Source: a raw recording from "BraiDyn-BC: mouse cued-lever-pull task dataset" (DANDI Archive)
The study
25 water-restricted, head-fixed mice were trained over 15 sessions to pull a lever with the right forelimb within 1 s of a tone and hold it for water. Wide-field cortical imaging was combined with behavioural measurements, to relate cortex-wide activity to movement and learning.

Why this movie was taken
It is one stretch of many sessions, not chosen for its content. Male VGluT1-Cre::Ai162 mouse VG1-GC#117, 209 days old, awake, training day 12. GCaMP6s in excitatory neurons reports population calcium, imaged through the intact skull. Olfactory bulbs at top, visual cortex at bottom, left hemisphere on the left. Left panel: blue-excited fluorescence, fixed contrast. Right panel: blue minus violet dF/F against each pixel's 25th percentile in the clip, -5.3% (black) to +27.8% (white); some blood-flow signal remains on vessels. 0-59.4 s, 199 frames, about 0.3 s each (9 raw frames averaged), so fast events are blurred. Scale not recorded. Tones (0.2 s): 3.9 s (missed), 19.9 and 27.2 s (successful pulls). Water: 20.9, 27.7 s. Longest pulls: 20.8-23.1, 27.6-29.9 s; shorter ones throughout, including 0.0, 5.3-7.3, 11.2-12.0, 15.5-16.0, 31.4-32.4, 35.0-35.6, 39.1-39.5, 43.9-44.4, 47.6-48.0, 52.7-53.2, 56.6-57.1 s, mostly with licking.

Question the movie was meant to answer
Does cortical activity change around tones, pulls, licking and water, and if so where and when?

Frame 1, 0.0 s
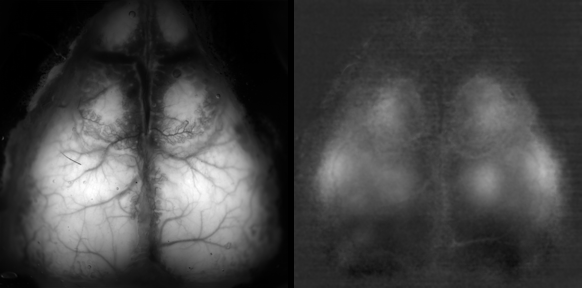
The dorsal cortex of an awake mouse, from the olfactory bulbs back to the visual areas, is seen through intact skull. Its excitatory neurons carry GCaMP6s, so each patch of signal sums calcium from many cell bodies and their processes, lagging and smoothing the spiking. Normally, frontal motor areas help drive limb, tongue and jaw movements, while somatosensory areas receive touch and body-position input; callosal fibres link the hemispheres. The experiment asks how these areas engage when a trained, thirsty mouse hears a tone, pulls with its right forelimb, licks and drinks.

The cortex is already active, in a mosaic rather than uniformly. Raised calcium fills paired frontal patches, probably motor cortex, paired lateral patches, probably face and mouth somatosensory cortex, and a more medial pair, perhaps limb or trunk somatosensory cortex, whose right member is the more sharply defined. Posterior, presumably visual, cortex sits low. A short pull and a lick-sensor contact coincide with this frame, so limb movement and licking are both likely contributors. What preceded the clip is not shown, so neither the start of this activity nor whether the pull was self-initiated can be judged. The near-symmetry argues against a purely right-forelimb signal. The thin bright line posteriorly follows a vessel and probably reflects residual blood-flow signal rather than neuronal firing.

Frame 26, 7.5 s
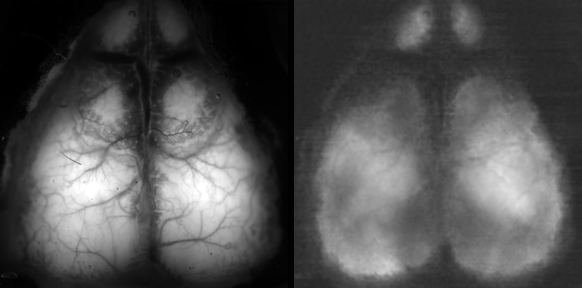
The cortex swings from a movement-linked active state to near silence and back. After the opening pull, calcium fades in the frontal patches but fills a band through probable limb, trunk and whisker somatosensory cortex by 1.2 s, as the olfactory bulbs rise. By 3.6 s, before the tone, almost the whole dorsal cortex and the bulbs are low, probably a pause in movement with GCaMP decay.

As the missed tone plays, the front re-engages first. By 4.2 s paired frontal patches and a right lateral, perhaps face-related, patch have risen from below baseline to about 4%, while medial somatosensory and posterior cortex stay deeply depressed. No pull or lick follows until 5.3 s, so this could be a cue response or preparation that never became a movement, but plain recovery from the trough is also possible in one trial. By 5.1 s a left posterior, probably visual, patch dominates, with only a weak right partner. During the 5.3-7.3 s pulling, both hemispheres activate broadly, including frontal cortex. Just afterward, frontal signal falls while somatosensory, left posterior and bulb signals persist or rise, partly repeating the first sequence. This could reflect lingering sensory feedback and sniffing, though breathing is not shown. The stronger right somatosensory signal again argues against a simple contralateral right-forelimb response.

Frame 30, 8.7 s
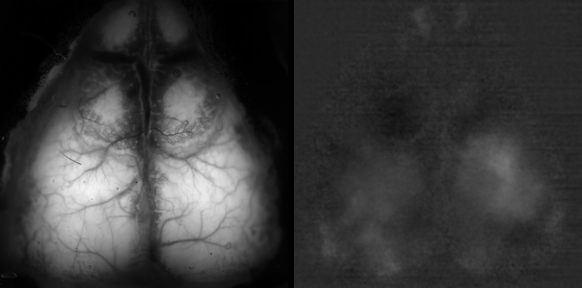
The cortex shuts down after the pull in an ordered way, from front to back. Frontal areas, already weak, fall slightly below baseline by 8.1 s, while both somatosensory regions, the posterior cortex and the bulbs still carry calcium. The bulbs and posterior areas then mostly fade by 8.4 s, and the left somatosensory region is nearly gone by 8.7 s. Excitatory firing has probably dropped sharply with the end of movement, leaving GCaMP6s to lose its calcium over about a second.

The frontal dip need not mean active inhibition: blood volume typically rises after activity and absorbs light, so imperfect correction could exaggerate it, and the baseline is itself only a low percentile.

The right somatosensory cortex outlasts its partner, its signal shrinking toward a more anterior core. Because it started higher, slower decay alone could explain this, but continuing input from the left body or whiskers, perhaps from posture or support, is also possible.

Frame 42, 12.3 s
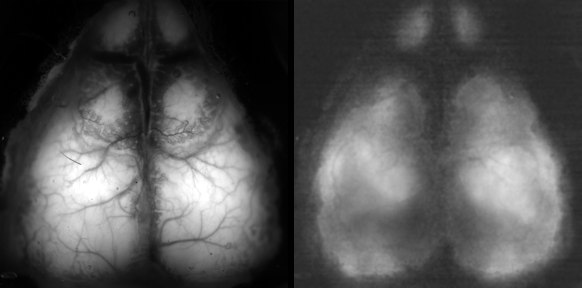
The cortex leaves its quiet state in steps, and nearly the whole dorsal cortex joins only with the pull. Paired frontal patches rise to nearly 4% at 9.6 s, then fade by 10.2 s, as a rim of right somatosensory cortex brightens. Posterior cortex follows: both probable visual areas gain calcium by 10.5 s, the left first and about twice as strongly, before the 11.2-12.0 s pull and without a tone. A left posterior patch also followed the missed tone, so such patches need not be sound responses; an arousal shift, eye movement or visual input could drive them. Fine vessel outlines at 11.1 s suggest a blood-flow change or very slight brain movement.

By 11.7 s frontal, somatosensory and lateral face-related areas have risen together in both hemispheres, and somatosensory cortex strengthens further by 12.3 s. Medial posterior cortex stays weaker. This fits arousal plus whole-body and orofacial movement better than a right-forelimb command alone. The brief frontal rise ended a full second before the lever moved, so no continuous frontal ramp leads into this pull.

The bulbs, below baseline from 9.0 to 11.1 s, recover by 11.7 s and rise only by 12.3 s, perhaps as sniffing resumes.

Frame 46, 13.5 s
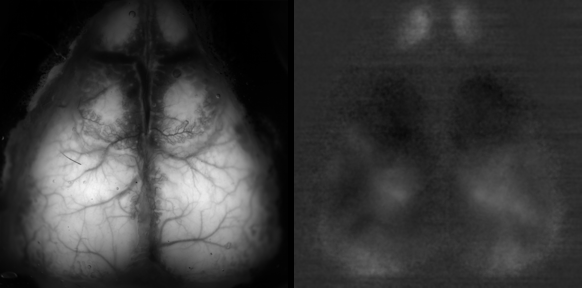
The cortex shuts down again after the pull, once more from the front backward. Although the lever pull ended at 12.0 s, calcium stays high through 12.6 s, when the right somatosensory area is still close to its peak and the left and frontal areas are already slipping. Lick-sensor contacts also ended at 12.0 s, so GCaMP6s lag or body movement more probably bridges that gap. Most of the loss then comes within about 0.9 s, and frontal cortex falls below baseline by 13.5 s. This second frontal dip shows the sequence is repeatable, but reduced firing and blood-volume residue remain hard to separate.

Somatosensory activity contracts to a small medial patch on the left and an oblique band on the right, perhaps trunk or hindlimb representations, with faint visual-area signal. The right side's advantage nearly disappears, and its residue is not the anterior core seen earlier, so the last active site varies between bouts.

The bulbs peak slightly after the cortex, at 12.6-12.9 s, and are still elevated at 13.5 s. They therefore trail the cortex rather than ignore it, perhaps because odour sampling or breathing changes with the same movement bout.

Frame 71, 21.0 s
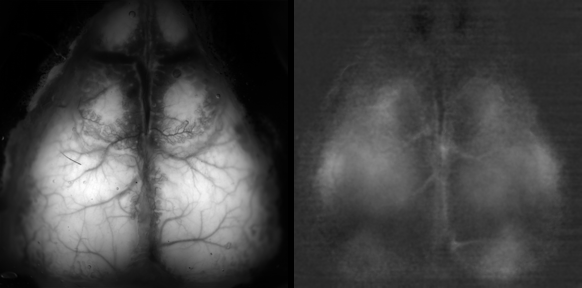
The cortex passes through another full cycle around an uncued pull, then reactivates in stages for a rewarded one. Weak frontal patches return from 14.4 s and lateral ones by 15.0 s, half a second or more before the 15.5 s pull. By 15.9 s frontal, somatosensory and lateral, probably orofacial, areas are active in both hemispheres. After the pull, probable visual cortex peaks near 17 s, and by 17.4 s frontal cortex is below baseline while posterior areas and the bulbs remain above their levels during the pull. The front-to-back shutdown is therefore not just staggered GCaMP decay: posterior areas can gain fresh drive after a pull, perhaps from arousal, eye movement or visual input.

At 19.8 s, just before the tone, little but weak visual patches remain. By 20.1-20.4 s paired frontal patches and a right lateral, perhaps face-related, patch emerge, reaching about 4% and 6%. They precede both the lever and the first lick contact, at 20.8 s, and resemble the pattern after the missed tone, so cue processing or preparation is likelier than movement feedback; recovery from the trough remains possible. At 21.0 s the broad movement pattern has returned, somewhat stronger in left frontal and somatosensory cortex, as expected for a right forelimb, though face areas are active bilaterally. Water came only 0.1 s earlier. The midline sinus and its veins brighten during both pulls, probably through blood flow.

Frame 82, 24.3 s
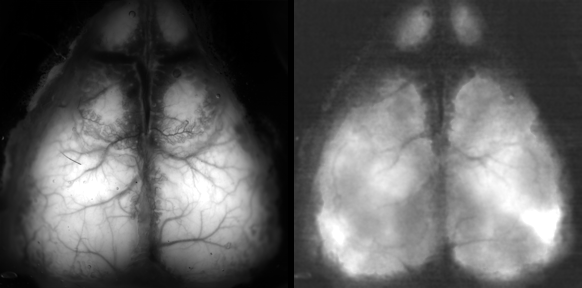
After the rewarded pull the cortex does not shut down; it moves from a patterned movement state into near-global activation. While the lever is held, probable motor and lateral orofacial areas reach a first peak near 21.3-21.6 s in both hemispheres, fitting licking and water intake. They then ease as medial somatosensory cortex builds, most clearly on the right by 22.8-23.1 s, while posterolateral cortex dips to or below baseline.

The lever is released at 23.1 s but pulled again at 23.5-23.8 s, with licking throughout and the strongest body movement of the clip, about three times the session average for 22-24 s. Frontal cortex therefore has no quiet period in which to dip, and frontal and somatosensory areas climb again. Small posterolateral patches appear on both sides by 23.7 s. By 24.3 s nearly the whole dorsal cortex and the bulbs are high, with posterolateral cortex, perhaps auditory or temporal association areas, strongest. No tone accompanies this. The vigorous movement is the plainest driver, with post-reward arousal, sniffing or unrecorded sound also possible; abnormal synchrony, reported in some GCaMP6 lines (PMC5604087), cannot be excluded. Vessels now look darker than the surrounding tissue, favouring a mainly neuronal signal, though blood flow may contribute.

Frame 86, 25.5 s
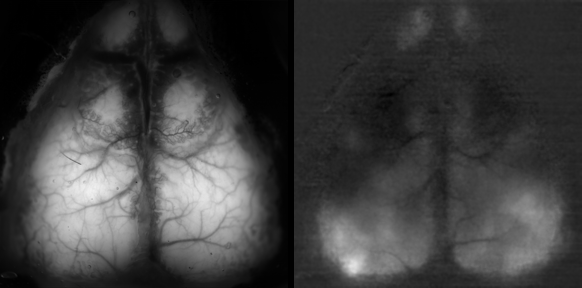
The cortex leaves its near-global active state by shutting down from front to back, without a pull or tone. Activation holds through 24.6 s, with left posterolateral cortex still gaining calcium while left frontal cortex already slips. Most of the loss follows within about 0.9 s, plausible for GCaMP6s decay after firing drops. By 25.5 s lateral frontal cortex is below baseline on both sides, but a medial frontal strip is spared, so the dip is regional. Delayed blood-volume absorption may still deepen it.

The last pull and lick ended at 23.8 s, so the frontal dip comes well over a second later; it follows the end of cortical activation, not the lever itself.

Posterior areas, probably visual and neighbouring association cortex, stay elevated. The left focus persists far back, while the right one moves medially before fading, suggesting continuing, shifting input rather than uniform decay. The bulbs stay strong until 24.9 s, then fade. This prolonged, uneven pattern makes a single brief synchronous discharge less likely, though not excluded.

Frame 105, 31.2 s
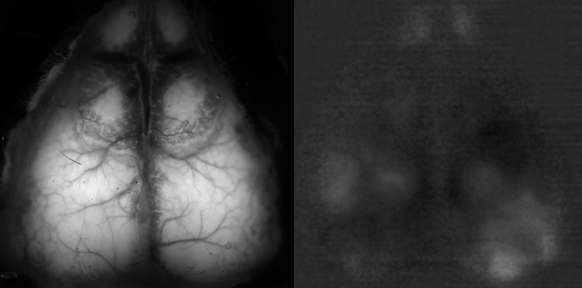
The cortex falls into its deepest trough so far, then re-engages for a second rewarded pull. By 26.4 s the below-baseline signal has spread from frontal to somatosensory cortex. By then the absorption-sensitive reference signal is back near baseline frontally and laterally, so delayed blood volume alone explains the dip poorly there; reduced firing is likelier.

Paired frontal patches are already returning by 26.7-27.0 s, before the 27.2 s tone, as is the left posterior focus. Lateral, probably face-related, patches and a right posterior one join as the tone sounds and strengthen by 27.6 s, when the lever moves. The frontal onset is thus not a response to this tone; cue processing could add to it, but preparation or early orofacial movement cannot be separated. By 28.2 s, half a second after water, activation is near-global in both hemispheres; the midline sinus flashes, probably through blood flow.

Medial frontal cortex eases by 29.4 s while the lever is still held, as somatosensory signal persists past release. Right posterior cortex, perhaps visual areas, stays active around a dimmer core while its left counterpart is low, suggesting lateralised input rather than arousal alone. By 31.2 s most activity has faded, with no second, later surge like that at 24.3 s.

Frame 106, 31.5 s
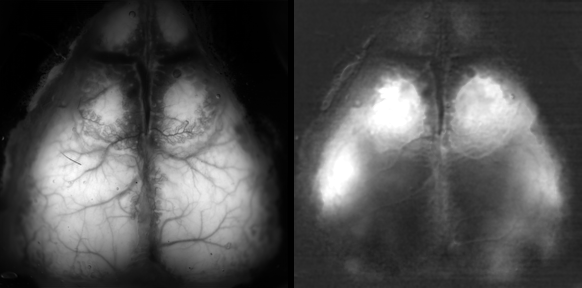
Frontal and lateral cortex switch on abruptly as an uncued pull begins at about 31.4 s. Within one frame, probable motor cortex and lateral, probably mouth and face, somatosensory cortex go from near baseline to among their strongest signals so far in both hemispheres, reaching the top of the displayed range. So fast and large a rise favours synchronous excitatory firing over blood flow; residual image motion is far too small to create it. Hypersynchronous events are known in some GCaMP6 lines (PMC5604087) and cannot be excluded. Only a faint left frontal patch and a weak left lateral focus precede it, so there is still no clear frontal ramp, though 0.3 s averaging could hide a brief one.

Medial, probably limb and trunk, somatosensory cortex stays low. In the 11.7 s bout these areas seemed to rise together; here frontal and lateral areas lead. Lick contacts begin at 31.6 s, so tongue and jaw movement would explain the bilateral pattern, and the stronger left side could add a right-forelimb component. The far right posterior focus eases slightly while the bulbs change little, so this is selective recruitment rather than global arousal.

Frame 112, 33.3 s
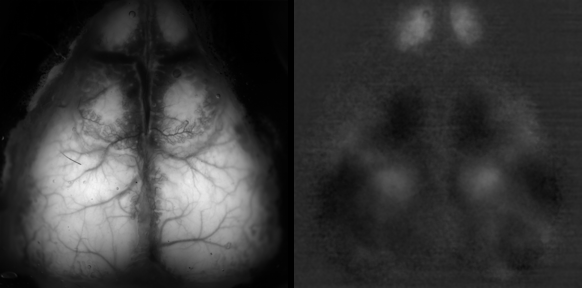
The cortex hands activity from frontal and lateral, probably mouth-related, areas to medial somatosensory cortex, then shuts down. Frontal and lateral calcium collapses from 31.8 s, while the lever is still held, so firing there was probably a brief burst around movement onset. The signal roughly halves within 0.5 s, quick for GCaMP6s, so spiking must have dropped sharply; motion and blood flow contribute little to so large a peak.

Medial, probably limb and trunk, cortex meanwhile gains calcium. It rises first and more strongly on the left by 32.1 s, as expected for feedback from a right forelimb; the right side catches up by 32.7 s. This is fresh drive, not merely slower decay. By 33.3 s only paired small patches remain, perhaps hindlimb or trunk.

The below-baseline signal is most evident in frontal and lateral areas that had been most active, fitting delayed blood volume, though reduced firing may contribute. The right posterior area holds a weak signal, then fades by 33.3 s. The bulbs climb steadily to about 10% at 33.0 s, well after the frontal peak, and outlast the pull, probably through breathing or sniffing.

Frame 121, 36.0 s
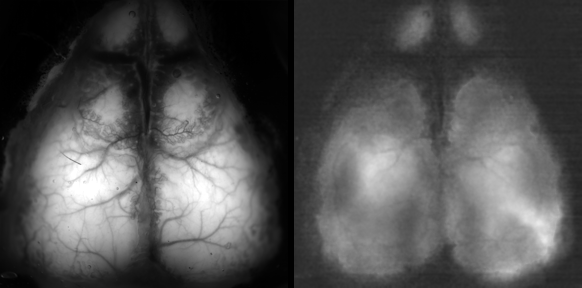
The cortex runs its movement sequence again, but this pull ends in near-global activation. Limb or trunk somatosensory residue fades by 34.2 s. At 34.8 s, around the onset of an uncued pull, paired frontal and lateral, probably mouth-related, areas switch on together. This repeats the previous bout's pattern and could reflect preparation or early licking, but 0.3 s averaging leaves its order relative to the lever unclear.

Posterior cortex meanwhile drops well below baseline on both sides, the right having begun to slip from 34.2 s, before the frontal switch. It had shown only weak activity, and the absorption-sensitive reference signal is at or slightly above baseline, so added blood volume explains this poorly; reduced visual-area firing is likelier.

That dip reverses within about a second. Left somatosensory cortex and a right posterolateral band strengthen most by 36.0 s, after release, as the bulbs rise. With no water or tone, this surge shows that reward is not required; arousal, sniffing and body movement remain candidates. Vessels turn from bright to dark against tissue, favouring a largely neuronal late signal.

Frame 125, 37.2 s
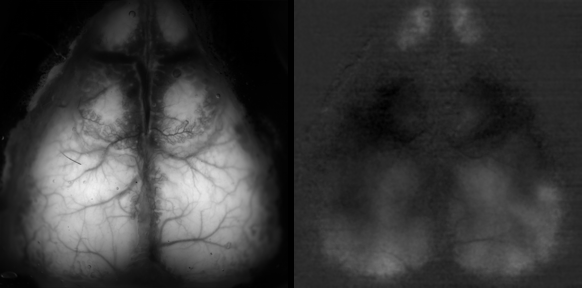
The cortex ends its global activation by shutting down from front to back, with no pull or tone to mark the change. Activation largely holds to 36.3 s, with right posterolateral cortex still strong while left frontal and somatosensory areas ease. Most calcium then falls within about 0.9 s, left frontal cortex ahead of right, and by 37.2 s lateral frontal cortex is well below baseline on both sides while a medial strip is relatively spared. The close match to the post-reward shutdown at 25.5 s suggests a recurring network transition, independent of water.

Frontal cortex was not the strongest area in this surge, so blood volume following the surge alone explains its deep dip poorly; a delayed response to its earlier movement burst, or reduced firing, could contribute.

Medial somatosensory and probable visual areas keep weak, paired signals, and a right lateral focus persists, probably from slower decay or continuing input. The bulbs dim only partly, so their excitatory mitral and tufted cells probably still receive breathing or odour drive.

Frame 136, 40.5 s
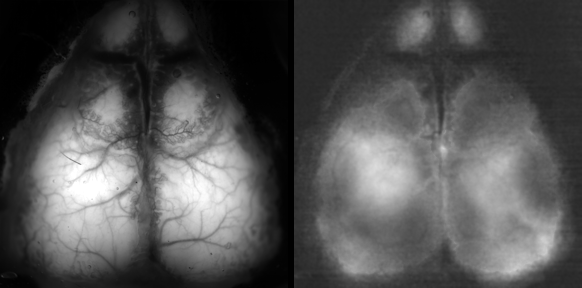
The cortex passes a trough backward while its front re-engages, building into another pull without tone or water. Signal falls to its lowest in frontal areas first, then lateral somatosensory cortex at 37.8 s and medial, probably limb and trunk, cortex at 38.4 s; posterolateral cortex rises briefly at 38.4 s, then drops back to about baseline by 39.0 s. Such a moving trough suggests areas cycling through low excitability in turn, though delayed blood volume after each area's activity could contribute. The posterior dip at 34.8 s may thus belong to this cycle rather than to movement onset alone.

Paired frontal patches, with a right lateral one, are already active at 38.4 s, about 0.7 s before the lever moves, so here a frontal build-up does precede the pull. At 38.7 s paired strips beside the midline, probably retrosplenial cortex, join them. Preparation or unrecorded movement could drive both. Frontal signal grows at pull onset as the midline sinus flashes, probably from blood flow.

Somatosensory cortex then takes over in both hemispheres, strengthening on the left to 40.5 s, when a second brief lever deflection and sinus flash occur. Right-forelimb feedback fits that side, but broad bilateral and bulb activity suggests added body movement, arousal or sniffing.

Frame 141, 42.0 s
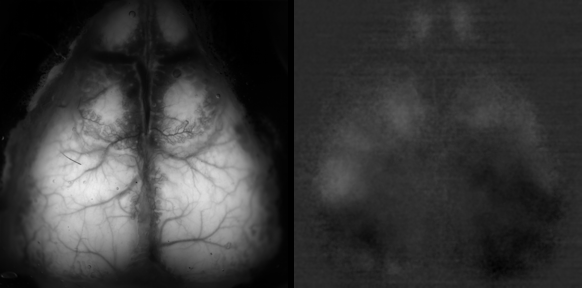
The cortex shuts down again after the pull, but its front begins to re-engage while the back is still falling. Broad activity holds to 40.8 s, then most calcium is lost by 41.7 s, plausible GCaMP6s decay once firing drops. Frontal areas reach near baseline by 41.4 s, while somatosensory and far-posterior patches linger. By 42.0 s faint paired frontal patches stand out, clearer on the left, nearly 2 s before the next pull. That is early for a movement command; unrecorded movement or spontaneous cycling are also possible.

The left somatosensory focus moves from probable limb or trunk cortex to a weaker lateral, perhaps face-related, area, through slower decay or continuing input there. Posterior cortex sinks below baseline, especially on the right, yet the previously strongest left somatosensory area does not, so local delayed blood volume alone explains the dip poorly.

Frontal cortex shows no clear dip this time, so my claim that one follows the end of activation is not a rule. The bulbs fade last, by 42.0 s.

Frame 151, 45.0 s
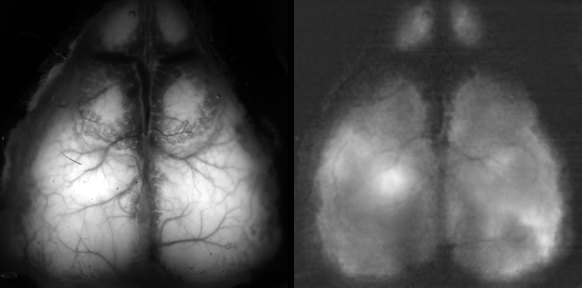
The cortex completes its trough, then swings within about 0.6 s into broad activation with an uncued pull. The faint frontal patches fade by 42.6 s, so they were not a sustained build-up to this pull, and the frontal dip I called absent was only delayed to 42.9 s. The trough then travels backward: frontal cortex returns to near baseline by 43.5 s as posterior cortex sinks, repeating the cycle seen near 38 s.

By 44.1 s, during the pull, both hemispheres have activated; the midline sinus flash again suggests blood flow or motion. Lateral, probably face-related, areas strengthen by 44.4 s. After release, left medial somatosensory cortex peaks in the same small region that was among the most depressed at 43.5 s. Its right counterpart was similarly depressed but stays weaker, so right-forelimb feedback is plausible, rather than rebound alone.

A right posterolateral band and the bulbs also rise, without tone or water, resembling 36.0 s; arousal or sniffing could contribute. Darker vessels favour a largely neuronal late signal.

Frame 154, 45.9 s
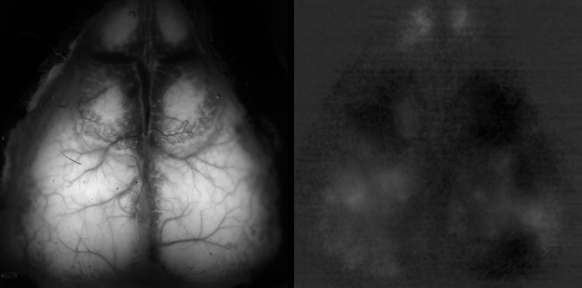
The cortex shuts down again about a second after the pull, without tone or water. Activation eases slightly by 45.3 s, then most calcium is lost within about 0.6 s, plausible for GCaMP6s once firing drops. Frontal cortex leads, slipping below baseline first on the right, then on both sides by 45.9 s, with a medial strip relatively spared on the left. This repeats the endings at 25.5 and 37.2 s.

Right posterior, probably visual, cortex is deeply depressed by 45.9 s, while somatosensory areas remain near or above baseline. The trough therefore does not always travel backward in order, as I suggested. That core was already less active than the posterolateral band beside it, which stays faintly raised, so delayed blood volume from local activity explains the dip poorly; reduced firing, perhaps through local inhibition, is possible.

Left somatosensory activity shrinks to a medial and a more lateral patch, through slower decay or continuing input. The bulbs hold until 45.6 s, then dim, again outlasting frontal cortex.

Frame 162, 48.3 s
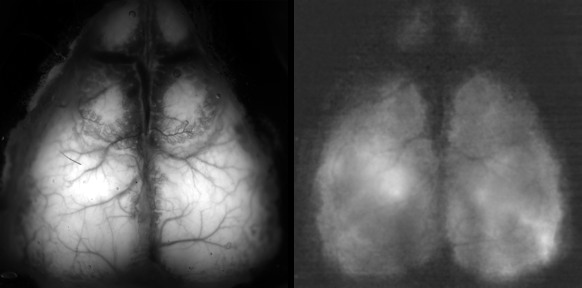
The cortex completes its trough, then runs the movement sequence again with an uncued pull. By 46.8 s somatosensory cortex has sunk below baseline on both sides while frontal cortex and narrow midline strips regain weak calcium and a left, probably visual, focus rises briefly to about 9%. So the frontal-to-somatosensory part of the backward sequence did recur; only the right posterior core dipped out of turn.

Paired frontal activity stays weak until 47.1 s, then frontal and lateral, probably mouth-related, areas switch on together at 47.4 s, around pull onset, fitting motor drive and licking. Posterior cortex is falling meanwhile, but the fall was already under way at 47.1 s: the left focus has collapsed towards baseline and the right core, briefly near baseline, is sinking again. This resembles 34.8 s and places the posterior decline just before movement onset, so it fits a phase of the cycle or preparation better than suppression by the movement itself.

By 48.0 s activation is broad. Frontal signal then eases as left medial somatosensory cortex peaks at 48.3 s, just after release, consistent with right-forelimb feedback. The right posterolateral band also strengthens, as at 45.0 s. The bulbs, below baseline through 47.7 s, recover last, perhaps with renewed sniffing.

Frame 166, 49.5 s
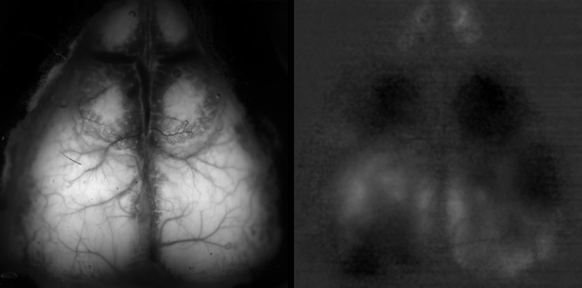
The cortex shuts down again from front to back, without tone or water, starting well after the lever was released at 48.0 s. Activation holds through 48.6 s, with left somatosensory and right posterolateral cortex strongest. Most frontal calcium is lost by 48.9 s, and both frontal areas fall below baseline by 49.2 s, deeper and wider on the right by 49.5 s.

Local troughs follow in right lateral, perhaps face-related, cortex and far-posterior left cortex. The left site was still active at 48.9 s, so delayed blood volume could deepen its dip. At 45.9 s the deep posterior dip was on the right, so the depressed side varies between bouts.

Paired strips beside the midline, probably retrosplenial cortex, lose more than half of their calcium from 48.6 to 49.2 s along with everything else, then stand out at 49.5 s because they stop falling and recover by about 1% while left somatosensory activity weakens and shifts laterally. Slower decay is therefore most of the explanation, with a little fresh input or vascular signal near the sinus possible. The bulbs strengthen to 48.9 s and remain raised, the right longest, probably through breathing or sniffing.

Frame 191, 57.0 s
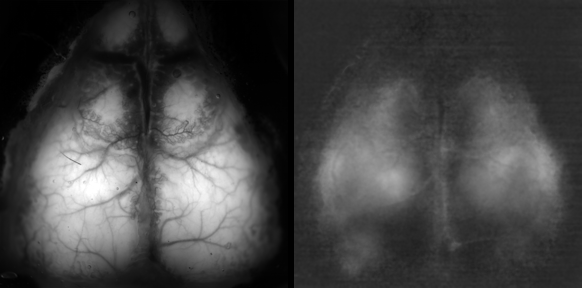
The cortex runs its cycle twice more, each ending in an uncued pull without water. A brief lever deflection at 50.4 s accompanies a weak, diffuse somatosensory rise that lasts to 50.7 s. At 51.0-51.3 s bilateral lateral, probably face-related, and frontal areas light up on their own, the right lateral patch reaching about 9% with no pull or lick contact, so this pattern does not require the lever. The trough this time runs forward: posterior cortex dips first, at 51.0-51.3 s, medial somatosensory cortex by 51.9 s and frontal and lateral cortex last, at 52.5 s. By 53.4 s, just after the pull, activation is broad; by 54.6 s it has collapsed, leaving frontal cortex low and small left somatosensory and far-posterior patches.

Posterior cortex is deeply depressed on both sides from 55.2 s, well over a second before the lever moves, and still low at 55.8 s while frontal and somatosensory areas weakly re-engage. Movement onset therefore cannot cause this dip, and by 55.8 s the absorption-sensitive reference is near or above baseline, so reduced firing in a low phase of the cycle fits better than blood volume.

By 57.0 s left medial somatosensory cortex is strengthening where it was strong at 53.4 s, around the end of the pull, as right-forelimb feedback would. The bulbs peak at 54.0 s and fall below baseline by 55.8 s, trailing the cortex by some 0.3-0.6 s, perhaps following breathing or sniffing.

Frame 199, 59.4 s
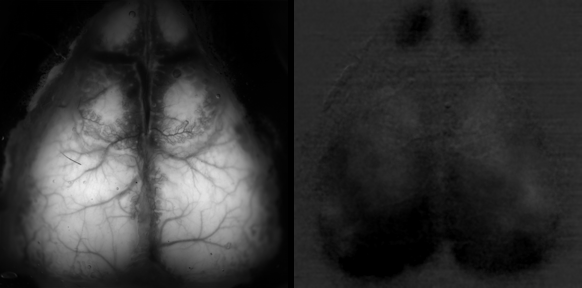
The cortex finishes its last activation and sweeps into another backward-moving trough, without tone or water. Left medial somatosensory cortex is strongest at 57.3 s, just after release, so right-forelimb feedback still fits. Posterior cortex and the bulbs join as activation spreads. Frontal areas are back near baseline by 57.9 s, and the right falls below it by 58.2 s.

The trough reaches medial somatosensory cortex by 58.8 s and lateral somatosensory cortex by 59.1 s, while a left posterolateral focus fades last. By 59.4 s both posterior, probably visual, areas are deeply depressed as frontal and right somatosensory cortex begin to recover. No pull is recorded here and body movement is low, so this dip looks more like a cycle phase than part of a pull. The absorption-sensitive reference over the visual areas is close to baseline, and left medial posterior cortex, only weakly active before, sinks very low, so reduced firing is more likely than delayed blood volume. The bulbs peak near 57.6 s and plunge with posterior cortex, as at 55.8 s, perhaps through shared arousal or breathing rhythms.

